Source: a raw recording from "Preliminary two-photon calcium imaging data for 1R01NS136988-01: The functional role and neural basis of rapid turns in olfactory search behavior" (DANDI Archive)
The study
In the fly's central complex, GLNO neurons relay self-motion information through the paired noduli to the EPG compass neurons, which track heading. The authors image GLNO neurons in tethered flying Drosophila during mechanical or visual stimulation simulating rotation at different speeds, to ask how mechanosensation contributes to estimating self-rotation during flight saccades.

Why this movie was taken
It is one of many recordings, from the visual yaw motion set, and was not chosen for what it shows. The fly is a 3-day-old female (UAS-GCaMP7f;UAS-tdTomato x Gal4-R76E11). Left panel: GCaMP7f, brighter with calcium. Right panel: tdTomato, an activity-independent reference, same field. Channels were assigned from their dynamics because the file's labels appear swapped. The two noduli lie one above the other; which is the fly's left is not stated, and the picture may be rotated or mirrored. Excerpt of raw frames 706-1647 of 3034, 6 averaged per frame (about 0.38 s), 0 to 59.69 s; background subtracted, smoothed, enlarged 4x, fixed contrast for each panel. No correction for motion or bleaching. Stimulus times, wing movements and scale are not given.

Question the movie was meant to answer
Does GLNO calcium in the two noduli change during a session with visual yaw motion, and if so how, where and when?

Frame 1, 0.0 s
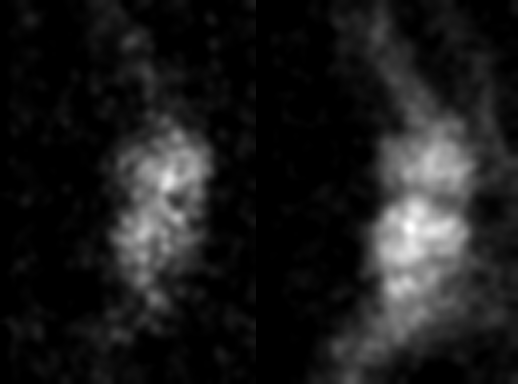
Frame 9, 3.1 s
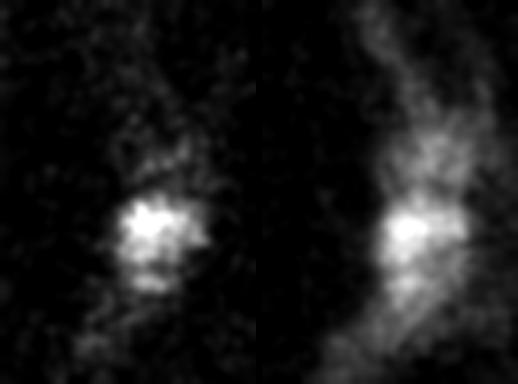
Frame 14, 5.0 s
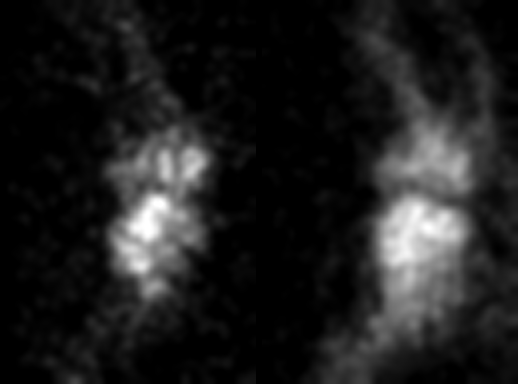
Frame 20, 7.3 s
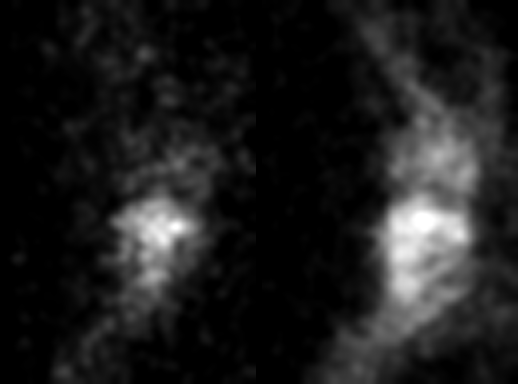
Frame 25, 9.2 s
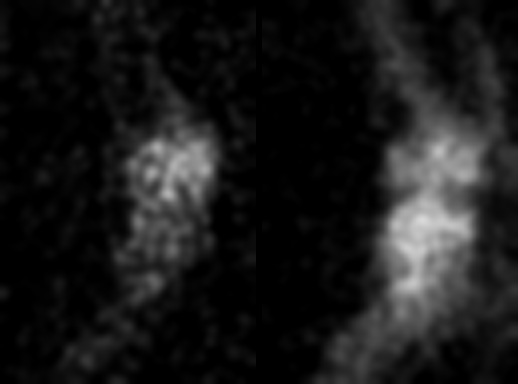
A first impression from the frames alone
Near-continuous left-right trading of GLNO calcium, with no stable resting balance. Seen: one nodulus loads while the other falls to a trace, then the lead reverses, many times in a minute. Swings last from under a second to 2-3 s, and balance is mostly a crossing point. tdTomato in both arbors persists (7.3, 20.3, 32.1, 45.2, 57.8, 59.7 s). Known: P-EN calcium in the noduli alternates with turning in walking flies, and the connectome places GLNO upstream of P-ENs. Inference: GLNO terminals carry a signed, bidirectional signal in which each side falls below its opening level as well as rising above it. Visual yaw, turning effort and internal drive are all possible sources.

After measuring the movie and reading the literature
Fly's left and right turn-signal neurons trade activity
In six of six tethered flies, neurons that feed turning information to the brain's compass were active mainly on one side at a time and kept swapping sides, but what drives the swaps was not recorded in these files and remains untested.

GLNO neurons bring self-motion signals into the noduli, where the connectome places them upstream of the P-EN cells that rotate the fly's compass. If GLNO supplies a turn signal, its two sides should oppose one another. Whether these signals follow rotation cannot be tested here: stimulus and wing records, darkness and a static scene are all missing. The opposition itself can be.

It is there in 6 of 6 flies, four with visual and two with mechanical stimulation (r -0.51 to -0.78), and no time-shifted pairing gives so low a value. In this clip the lead changes hands in 24 runs, typically 1-3 s and once 6.9 s.

The reader's refutation test needs care, because tdTomato also swings oppositely, at 13-17% of the green amplitude. Red swings follow the map of green change better than that of red brightness in 12 of 12 noduli, though sometimes narrowly. Green leaking into the red detector predicts that. Background subtraction does not explain the seesaw, since dim surrounding tissue rises with nodular signal. Averaging six frames blurs fast switches but cannot create opposition.

Two phrases need softening. Both noduli are sometimes dim together: 11% of this clip and 9-30% across flies, with 4-13% in this clip as the threshold moves. That is less than independent noduli would give, but 'no stable resting balance' is not shown. And the 'trace' is a floor near a quarter to a third of peak, darkened by display contrast.

What drives it is open. Three visual flies overlapping in imaging time agree at zero lag (mean r 0.49, p about 0.01), which suggests a shared stimulus programme. Against this, reversing one trace in time still gave r of 0.47 and 0.44 in two pairs, only one pair passes alone, and lag-searched tests fail. The reviewed fly lacks the others' 12 s rhythm.

Is the signal two-way? At least 1.9 s after falling, a low nodulus tends to lie lower when its partner is high: negative slopes in 12 of 12, beyond a shifted-partner null in 10 of 12, by 7-21% of range. Two noduli show no difference in medians, and one has no both-low frames. Suppression is favoured, but true rest was not recorded.

The nearest known result is P-EN 'flip-flopping' between noduli with turning in walking flies; locust counterparts respond oppositely to left and right yaw. I found no printed GLNO recording in the open collection and no paper for this dataset. This is a repeated, expected result in a new cell type, in tethered-flight sessions, without its link to turning.

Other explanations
1. Turning effort, efference copy or optomotor steering. FOR: main fly switches irregularly without a 12 s component; the two mechanosensory flies seesaw without agreeing in time (r=-0.13). AGAINST: zero-lag agreement of visual flies, itself weakened by the time-reversed control. Optomotor steering would also be stimulus-timed, so wing data are needed. 35-40% as main driver in this clip.
2. Internally driven flip-flop or mutual inhibition. FOR: two-peaked index; both-high states rarer than independence (3-12% against 13-25%); partner-dependent floor. AGAINST: both-low states occur; opposite tuning to one input gives the same pattern. 15%.
3. Motion, focus or tilt. FOR: main-movie shifts span 8.5 x 14.5 enlarged px, about 2 x 4 original; red swings oppositely. AGAINST: red swing is 13-17% of green and follows the green map; seesaw survives registration and is present in flies with shifts under 4 enlarged px. Below 2%.
4. Processing: per-frame background subtraction, averaging, excerpting, crosstalk. Dim tissue outside the noduli rises, not falls, with total nodular signal in 6 of 6 and no dim nodulus pixels are clipped at black, so over-subtraction does not explain the opposition. Averaging 6 raw frames (0.38 s) blurs fast switches and could turn fast alternation into apparent balance; it cannot create opposition. One excerpt of about a minute per fly limits dwell times and periods, not the existence of the seesaw. Light spill would make the noduli covary. Below 2%.
5. Other cells labelled by R76E11. Not tested. About 5%.

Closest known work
NEAREST, PMC5440168 (opened; Turner-Evans 2017): P-EN calcium shows 'an apparent flip-flopping of activity between the two noduli as the fly made turns'; left-right difference correlates with angular velocity (R=0.65, 10 flies); single P-ENs depolarise for one direction and hyperpolarise for the other, about half-maximal at zero rotation. SAME: nodulus seesaw. DIFFERS: P-EN not GLNO, walking in darkness not tethered flight, and velocity was measured. LEFT AS NEW: the same seesaw in GLNO input terminals during tethered-flight sessions, without its velocity link.
PMC9477501 (opened; Hulse 2021): GLNO input to PENs in the noduli; anatomy. Cites Shiozaki 2020 for PFN nodulus activity reflecting turning in flight (not opened).
PMC10175609 (opened; locust): CL2 neurons respond oppositely to left and right simulated yaw; GLNO proposed as possible asymmetric input. Different species and cell.
PMC7793622 (opened): LNa calcium tuned to airflow direction, sign-inverted relative to its targets. Related LAL-to-nodulus input, different cell and cue.
PMC6283239 (opened): R76E11 labels the gall/LAL neuron with output in NO1; anatomy.
PMC10705278 (opened): no match for LNO/GLNO terms. PMC8356802: tried, not in the open collection.

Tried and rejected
Motion or tilt as cause: rejected. Background over-subtraction and clipping: rejected as main cause. Red antagonism as refutation: attributed to bleed-through; its coefficient (0.95-1.5 red counts per green count) was fitted to the same data, so the map comparison carries the weight. Fixed common period: rejected; best periods 9.5, 12.15, 12.5, 11.8 s (visual), 9.75 and 4.6 s (mechanosensory). Lag-searched timing: no pair significant. Time-reversed control: did not return to zero, so confidence in stimulus locking was lowered. Mechanosensory alignment: none; frame rates differ and programmes may too. First both-low comparison lacked decay control; replaced by the age regression, then by frames at least 1.9 s after falling with a shifted-partner null.

